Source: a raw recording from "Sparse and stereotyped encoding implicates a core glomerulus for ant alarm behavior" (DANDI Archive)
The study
The authors image odour-evoked calcium in the antennal lobe, the first smell centre of the brain, in living clonal raider ants (Ooceraea biroi). They ask how alarm pheromones are represented across its glomeruli and how alike this is between individuals. Other recordings use other alarm pheromones, general odorants or paraffin oil (negative control).

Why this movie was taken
It is one recording of many, not chosen for what it shows. A worker 97-104 days into adulthood received the alarm pheromone 4-methyl-3-hexanol (48%) from 2.3 to 7.3 s. GCaMP6s is in olfactory sensory neurons (ObirOrco-QF2, 15xQUAS-GCaMP6s); their axons end in the glomeruli and brighten as calcium rises. Right antennal lobe, two-photon; up is lateral, right is anterior, though the picture may be rotated or mirrored. Left: fluorescence, fixed contrast, dim planes brightened. Right: rise over the first two volumes, black 0% or less, white +395% (scale set for this movie); falls are not shown. 40 volumes, about 1.2 s apart, 0-47.18 s; 0.385 µm per pixel. Maximum projection of 8 of 33 planes (35-140 µm deep, 15 µm apart), so depth is lost and activity between planes may be missed. Sideways shifts were corrected; depth drift and bleaching were not, and movement can cause speckle, patches or bright edges at right.

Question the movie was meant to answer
Does calcium in the antennal lobe change around the odour pulse and, if so, where, when and for how long?

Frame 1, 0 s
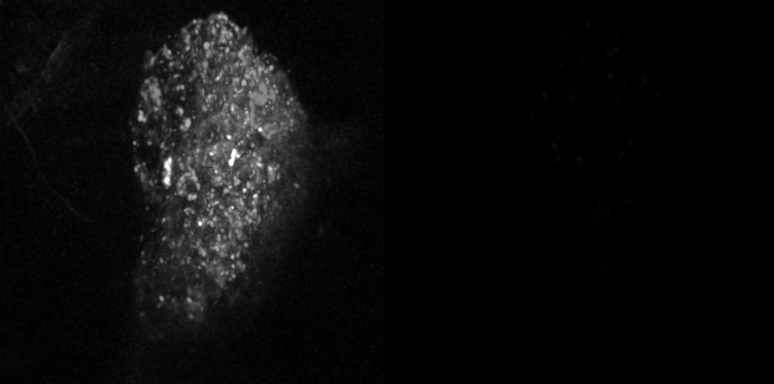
The antennal lobe is waiting for odour: sensory axons from the antenna fill it, carrying GCaMP6s at resting calcium. Each olfactory sensory neuron typically expresses one main odorant receptor together with Orco, and in insects generally, axons sharing a receptor converge on the same glomerulus, where they synapse onto projection neurons and local interneurons. Ants have hundreds of glomeruli, which fits the densely packed, mottled lobe here. Because the reporter is in the sensory neurons, the signal reports presynaptic input, not what the lobe sends onward.

When 4-methyl-3-hexanol arrives at 2.3 s, receptors tuned to it should depolarise their neurons, and calcium should enter the terminals through voltage-gated channels. The test is whether this lights a few glomeruli or many, and for how long.

For now the terminals look quiet. Resting fluorescence is uneven, with some very bright spots, but that probably reflects reporter level, axon density or autofluorescence as much as resting calcium, so bright does not mean active. The rise map is almost empty, with only faint scattered specks that could be noise or slight spontaneous fluctuation. This volume is also half of the baseline, so near-zero change is partly built in.

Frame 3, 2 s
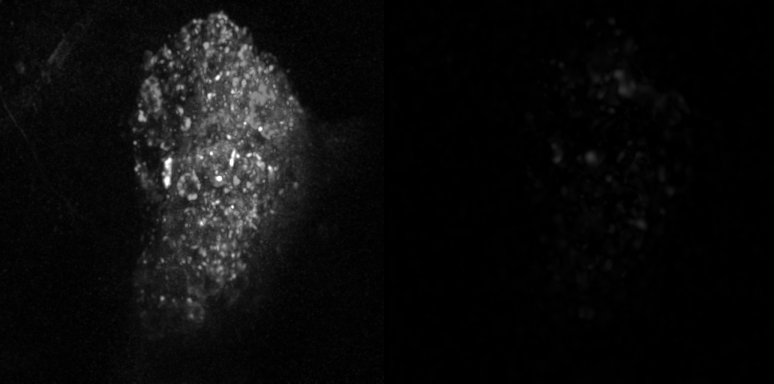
The lobe has just met the odour, and its calcium signal is no longer clearly at rest, but this volume cannot yet show a pheromone response. It falls within about a tick of pulse onset at 2.3 s, when 4-methyl-3-hexanol may only be starting to bind receptors on the antenna. The rise map, almost empty over the first two volumes, now has weak patches scattered across the lobe and along its anterior edge, all far below the top of the scale. A compact spot near the lobe's centre has brightened sharply, and could be the first terminals filling with calcium.

Much of the rest probably comes from movement: a ring-shaped glomerulus looks more complete, a bright rod beside it has thinned, and tissue outside the lobe has changed too, as if the brain shifted in depth. The ant may have stirred as the odour arrived. True input should strengthen and stay confined to the same glomeruli.

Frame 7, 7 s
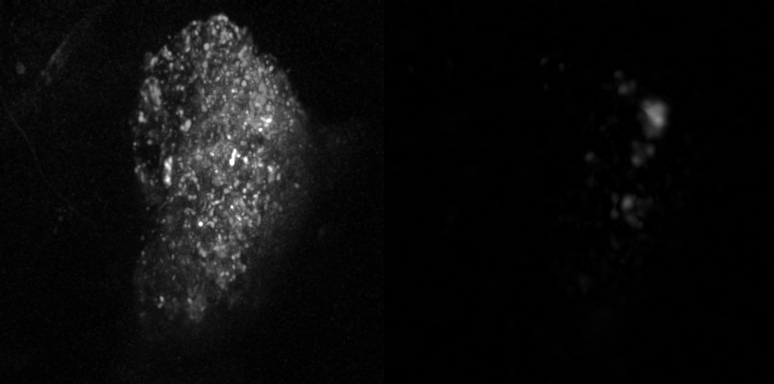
Sensory axons ending near the lobe's anterior edge are now filling with calcium, and this is the first convincing response to 4-methyl-3-hexanol. Nothing new appears until about 6 s, when one broad patch in the lateral half begins to brighten while the scattered weak patches are already fading. By 7 s its brightest part has reached half the scale, roughly a tripling of fluorescence. Smaller clusters medial to it rise in the same last step, and most of the lobe stays dark. That suggests input through a few receptor types, though the patch could be one large glomerulus or several overlapping in depth.

With volumes 1.2 s apart, the delay is about 2.5-3.7 s, too long for receptor signalling alone. A second 4-methyl-3-hexanol trial in this ant starts just as late, so slow odour delivery is the likely main cause, with GCaMP6s's gradual rise adding to it.

The central spot I suggested might be first input held level and then faded, so it was probably movement. The ring-shaped glomerulus and scattered patches fade further at 7 s, as the brain shifts back toward its starting depth, so the smaller clusters need confirming.

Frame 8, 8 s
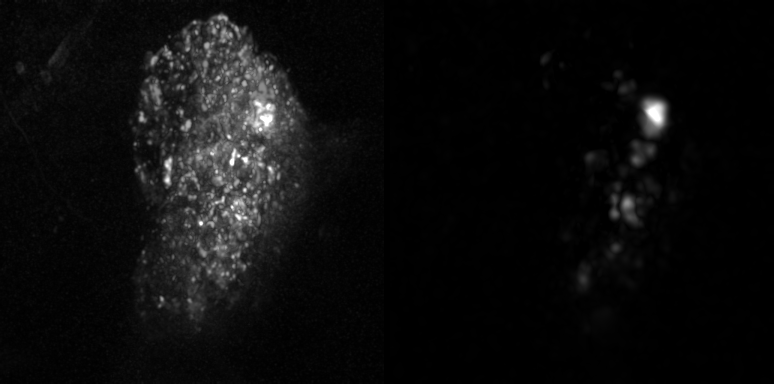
Calcium keeps climbing in the same sensory terminals, although the valve closed at 7.3 s. The anterior patch in the lateral half now reaches the top of the scale, about five times its baseline fluorescence, and stands out in the fluorescence itself. Odour that reached the antenna late is probably still there, and GCaMP6s lags behind calcium, so this rise need not mean firing that outlasts the stimulus.

The patch has a saturated core and a dimmer medial flank, so it may hold two or more glomeruli with unequal drive, or one cut unevenly by the widely spaced planes.

The smaller medial clusters I wanted confirmed have stayed in place and strengthened, which favours real input over movement. Weaker spots have joined further medially, more tentatively. The response is therefore graded, one dominant input and several weaker ones, perhaps from receptors with lower affinity for 4-methyl-3-hexanol. Most of the lobe remains dark, so recruitment is still sparse.

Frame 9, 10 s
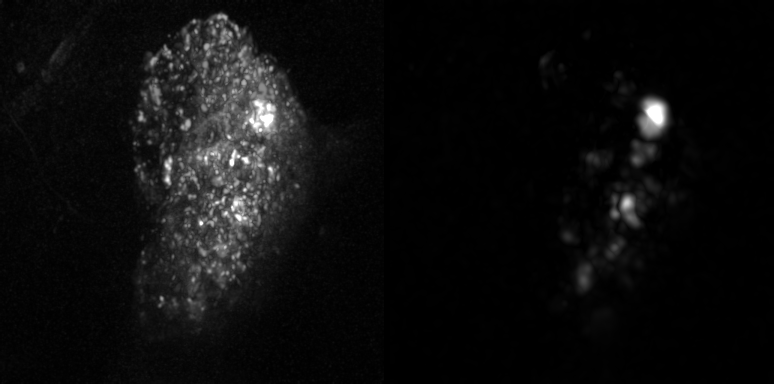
Sensory input to the lobe is still building two to three seconds after the valve closed, but now unevenly between sites. The medial flank of the dominant anterior patch has risen most clearly and meets the saturated core along a sharp, straight border. The two therefore look more like neighbouring glomeruli with separate inputs than one glomerulus with a gradient, though terminals at different depths overlapping in the projection could give the same edge. The core is clipped at the top of the scale, so its own rise or plateau cannot be judged.

The cluster just medial to the patch has nearly levelled off, while the elongated site beyond it and the weak medial spots have gained. A faint site further posterior has also emerged. Different receptor affinities or lingering odour could stagger these inputs, with GCaMP6s smoothing them. The medial spots I called tentative have persisted in place, which favours real input, but most of the lobe is still dark.

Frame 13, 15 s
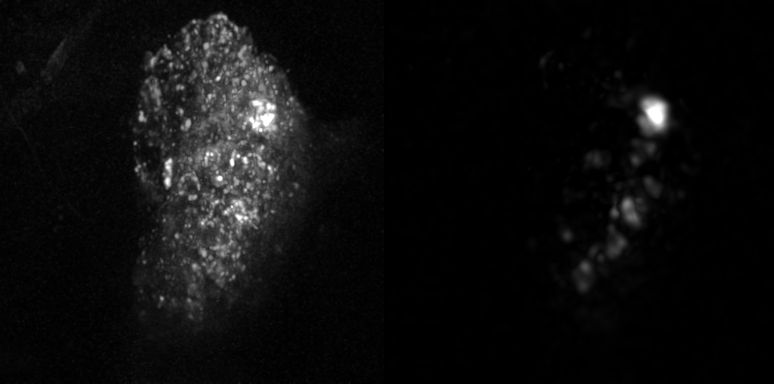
The sensory input has stopped building as a whole, and its parts now follow different courses. Terminals in the dominant core stay clipped at the top of the scale more than 7 s after the valve closed, so their calcium is still far above baseline, although the fluorescence there has begun to ease. The elongated site peaks near 11 s and then loses more than a third by 15 s; it, the medial flank and the cluster next to the flank all drop most in a single step at about 12 s. The weaker inputs may decline first as lingering odour falls below what their receptors detect. Because the core is clipped, though, this contrast cannot by itself show that core and flank have separate inputs.

The abrupt step also has another possible cause. From about 12 s the ring-shaped glomerulus becomes clearer and the nearby rod fades, the same signature of a depth shift as at 2 s, so part of these losses may be movement. Two weak sites, one anterior to the elongated site and one medial to it, instead rise slightly until about 13 s and then hold. They could be late-recruited terminals or come from the same shift.

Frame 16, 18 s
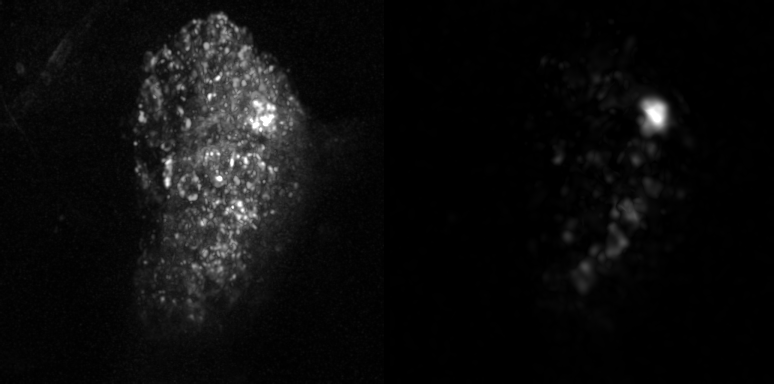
Calcium is now draining from the responding terminals at different rates. The elongated site keeps losing most, down to well under half its 11 s peak, and the most medial cluster dims slightly, while the posterior site and the triangular site between the elongated and most medial ones barely change. The dominant core still reaches the top of the scale about 11 s after the valve closed, but its clipped area has halved, so this strongest input is declining too. Its persistence could reflect sensitive receptors still detecting residual odour, or simply a higher peak that takes longer to clear through calcium extrusion and GCaMP6s decay.

Fine, weak speckle spreads through the lateral and posterior lobe from 16 s. I do not read it as new recruitment: it arrives with a sharper ring-shaped glomerulus and altered resting detail much like that at 4-5 s, so the brain has probably completed the depth shift that began near 12 s. Because the elongated site falls during that same shift, some of its loss may not be calcium. The core and triangular site, holding their shapes, are the safer evidence for lasting input.

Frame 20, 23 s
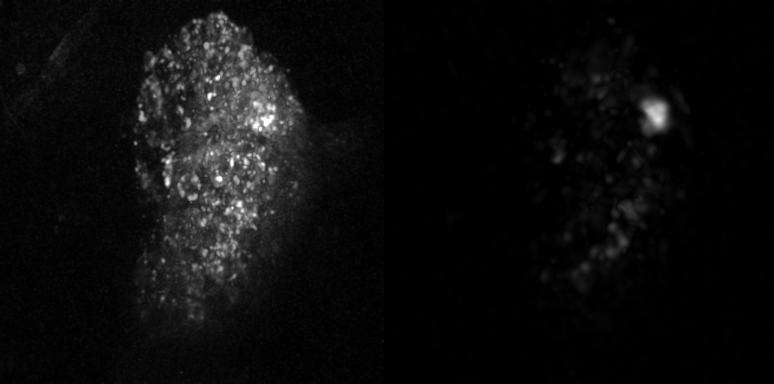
The sensory terminals are now all losing calcium, including the strongest. The dominant core's clipped area shrinks step by step and is essentially gone by about 21 s, and by 23 s its brightest part is a little over four times baseline. The core keeps its shape and place while it dims, and resting detail elsewhere is now steady, so this is probably real calcium loss rather than a depth shift.

The most medial cluster and the posterior site fade most. The triangular site, nearly steady earlier, now dims too, so its input is also ending. It is now about as bright as the elongated site, which was more than twice as strong at its peak. The core's medial flank loses about a quarter of its rise, so it is not spared.

Even so, the core remains several-fold above baseline nearly 16 s after the valve closed. GCaMP6s usually decays within seconds once firing stops, so slow sensor kinetics alone are an unlikely explanation; lingering odour or continued receptor firing probably sustains it. The weak lateral speckle and a spot near the bright rod persist or strengthen slightly, which fits the brain still sitting at a shifted depth.

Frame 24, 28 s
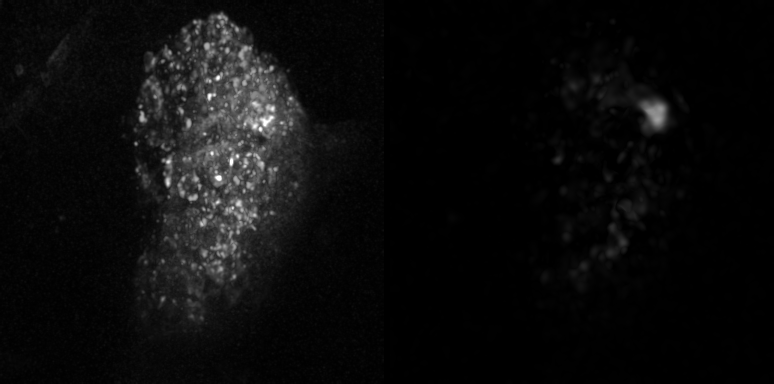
The responding terminals keep losing calcium, and the lobe is slowly returning toward rest with no new convincing input. The dominant core dims steadily, its brightest part falling from about 85% of the scale at 23 s to about 60% at 28 s, while keeping its shape. It is still over three times baseline about 20 s after the valve closed, so the drop is slow and smooth, as expected if residual odour is thinning or receptors are gradually falling silent. Uncorrected bleaching could add a little to it.

The medial chain of weaker sites fades over the same interval, and by 28 s its members are only faintly above baseline, as is the posterior site. The strongest input is also the most persistent, but the order does not hold within the chain: the elongated site, once the brightest of them, is now no stronger than the triangular one.

A faint haze spreads lateral and posterior to the core from 24-25 s and stays. It lacks glomerular borders and appears as fluorescence there turns more diffuse, so a depth shift is likelier than late recruitment.

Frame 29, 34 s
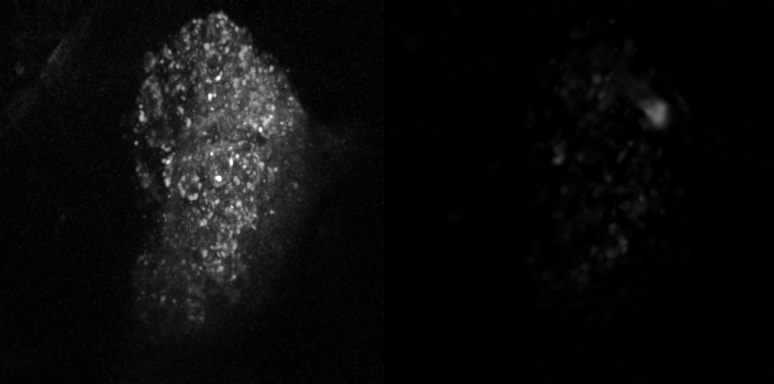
The dominant sensory terminals are still losing calcium at a slow, steady pace, and the rest of the response has nearly gone. The core's brightest part dims from about 60% to 40% of the scale, so almost 27 s after the valve closed its fluorescence is still about two and a half times baseline. Its bright cluster fades in the fluorescence too, and it stays in place, so true calcium decline remains the best reading, with bleaching perhaps adding a little. Such a gradual tail, without an abrupt stop, would fit odour slowly leaving the antenna or its receptors; a recording from the terminals alone cannot separate these.

The core's medial flank fades faster, losing more than half of its remaining rise, and the medial chain is now barely distinguishable from the surrounding speckle.

The spot beside the bright rod, at the lobe's posterior edge, instead strengthens slightly through the interval. It also appeared at 2-6 s and vanished when the brain shifted back at 7 s, so it is probably movement rather than delayed input.

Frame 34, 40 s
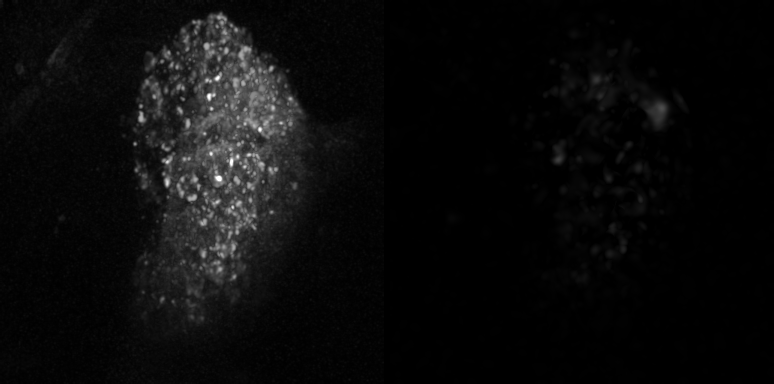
The dominant sensory terminals are still clearing calcium, and input to the lobe is now close to its end. The core's brightest part falls from about 40% to 30% of the scale, so its fluorescence is still a little over twice baseline almost 33 s after the valve closed. It dims in place with no sudden step, which again fits odour slowly thinning at the antenna or receptor neurons gradually ceasing to fire.

I had allowed bleaching a small part in this decline, and it is indeed minor: the lobe as a whole is only about a tenth dimmer than before the odour and loses only about 1% in this interval, far less than the core.

The medial flank merges into the faint haze, and the medial chain can no longer be told from speckle. A thin streak along the lobe's anterior edge, beside the core, stays faint and does not clearly change; its edge-like shape suggests movement, not newly recruited terminals.

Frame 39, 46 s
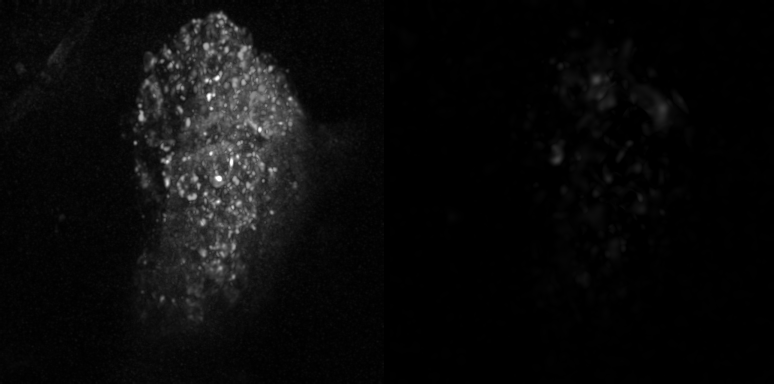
The lobe's strongest sensory input has almost returned to rest. The dominant core's brightest part drops from about 30% to 20% of the scale, so its terminals are at most about 1.8 times baseline nearly 39 s after the valve closed. In the fluorescence itself the core is back to about its level before the odour, so little calcium signal is left. Residual odour thinning at the antenna, or the last receptor neurons falling silent, remains the likely cause.

By 45-46 s the core also loses its compact outline and blends with the nearby haze. Resting detail elsewhere stays steady, so this looks like the core fading into a constant haze rather than a new shift, but what remains cannot be cleanly assigned to calcium. The spot beside the bright rod persists, still best explained by movement.

Overall, 4-methyl-3-hexanol drove one dominant input and a few weaker ones in this ant. They appeared at about 6-10 s, and the strongest outlasted the others by many seconds, while most of the sampled lobe showed no convincing response.

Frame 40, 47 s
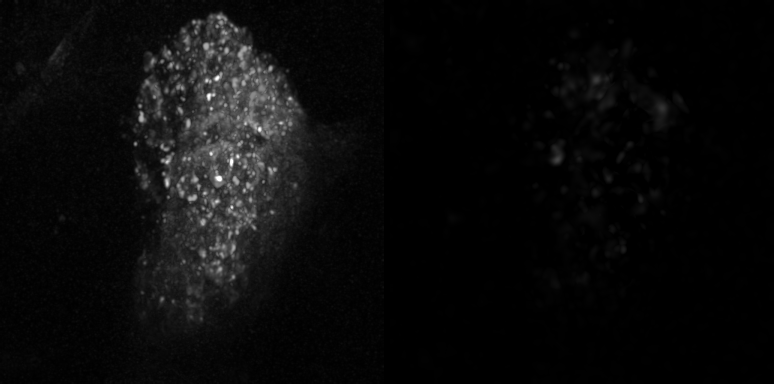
The lobe's sensory input does not visibly change in this last step. Terminals at the dominant site stay weakly above baseline, at roughly a fifth of the scale at most, almost 40 s after the valve closed. The tissue holds its position too: the ring-shaped glomerulus and the speckle across the lobe look as they did one volume earlier, and no glomerulus brightens as a whole.

The remaining signal at the dominant site keeps the curved, smeared outline it had at 46 s, with no sign of calcium spreading to neighbouring terminals. Some residual calcium there is plausible, but it is now no stronger than the persistent spot beside the bright rod, which I attribute to movement. The recording therefore ends before a clean return to baseline can be shown, so the full length of the strongest response, and whether lingering odour or continued receptor firing sustained it, remain open.

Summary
Olfactory sensory neurons carry odour information from the antenna to glomeruli, and GCaMP6s in their terminals reports presynaptic calcium there. The terminals were quiet at 0 s, and the weak changes from 2 to 6 s were probably movement. About 6 s, some 2.5-3.7 s after the valve opened, calcium began rising in a patch near the anterior edge of the lobe's lateral half. This patch reached at least about five times baseline by 8 s, while a chain of weaker sites extending medially rose until about 10-12 s. The sites then diverged: the elongated site and the core's medial flank dropped from about 12 s, partly during a depth shift, and the chain was nearly lost in speckle by 34 s. The dominant core stayed at the top of the scale until roughly 20 s, fell to about two-fifths of the scale (some 2.6 times baseline) at 34 s, and was only weakly above baseline at 47 s. Lingering odour or continued receptor firing probably sustained it. Most of the sampled lobe showed no convincing response.

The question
Yes: calcium rose after the odour arrived, strongly at one anterior site in the lateral half and more weakly in a few sites medial to it. The movie answers this clearly for the dominant site, which is absent at 0 s, strong at 8 and 18 s, reduced at 34 s and faint at 47 s. The weaker sites are most credible at 8-11 s, when the brain sat near its starting depth; from about 12 s a shift confuses them. A second 4-methyl-3-hexanol trial in this ant lit the same core, neighbouring cluster and elongated site after the same delay, which supports real input. A 4-methyl-3-heptanol trial left the core dark, so an air puff alone is an unlikely cause of the core response. The full duration is unresolved, since recording ended before a clean baseline. Falls are hidden, planes are sparse, and no paraffin-oil control was compared.

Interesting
First, the dominant input outlasts the pulse by more than 30 s, decaying from 22 s with a time constant of roughly 12-15 s. This could be lingering odour or sustained receptor firing. I am confident of the persistence until about 40 s, but not of its cause. Measuring odour at the antenna with a photoionisation detector while recording sensilla would separate them.

Second, the core and its medial flank meet at a sharp border and fade differently: from 23 to 34 s the flank lost about four-fifths of its rise and the core about half. They may be neighbouring glomeruli receiving different receptor types; I am moderately sure, because overlap in depth could mimic this. Finer planes, glomerular labelling and a concentration series would test it.

Third, the weaker sites do not fade together: the elongated site drops from about 12 s while the triangular one holds until about 18 s. In the second trial the elongated site faded more slowly and the triangular one was weak, so this order is probably not a fixed property of their receptors; movement may set part of it. More interesting is that 4-methyl-3-heptanol lit the elongated site but not the core. The two sites may receive receptors with different tuning to these similar alcohols. My confidence is low with single trials and sparse planes; repeated trials of both odours at several doses with a depth-stable marker would test it.

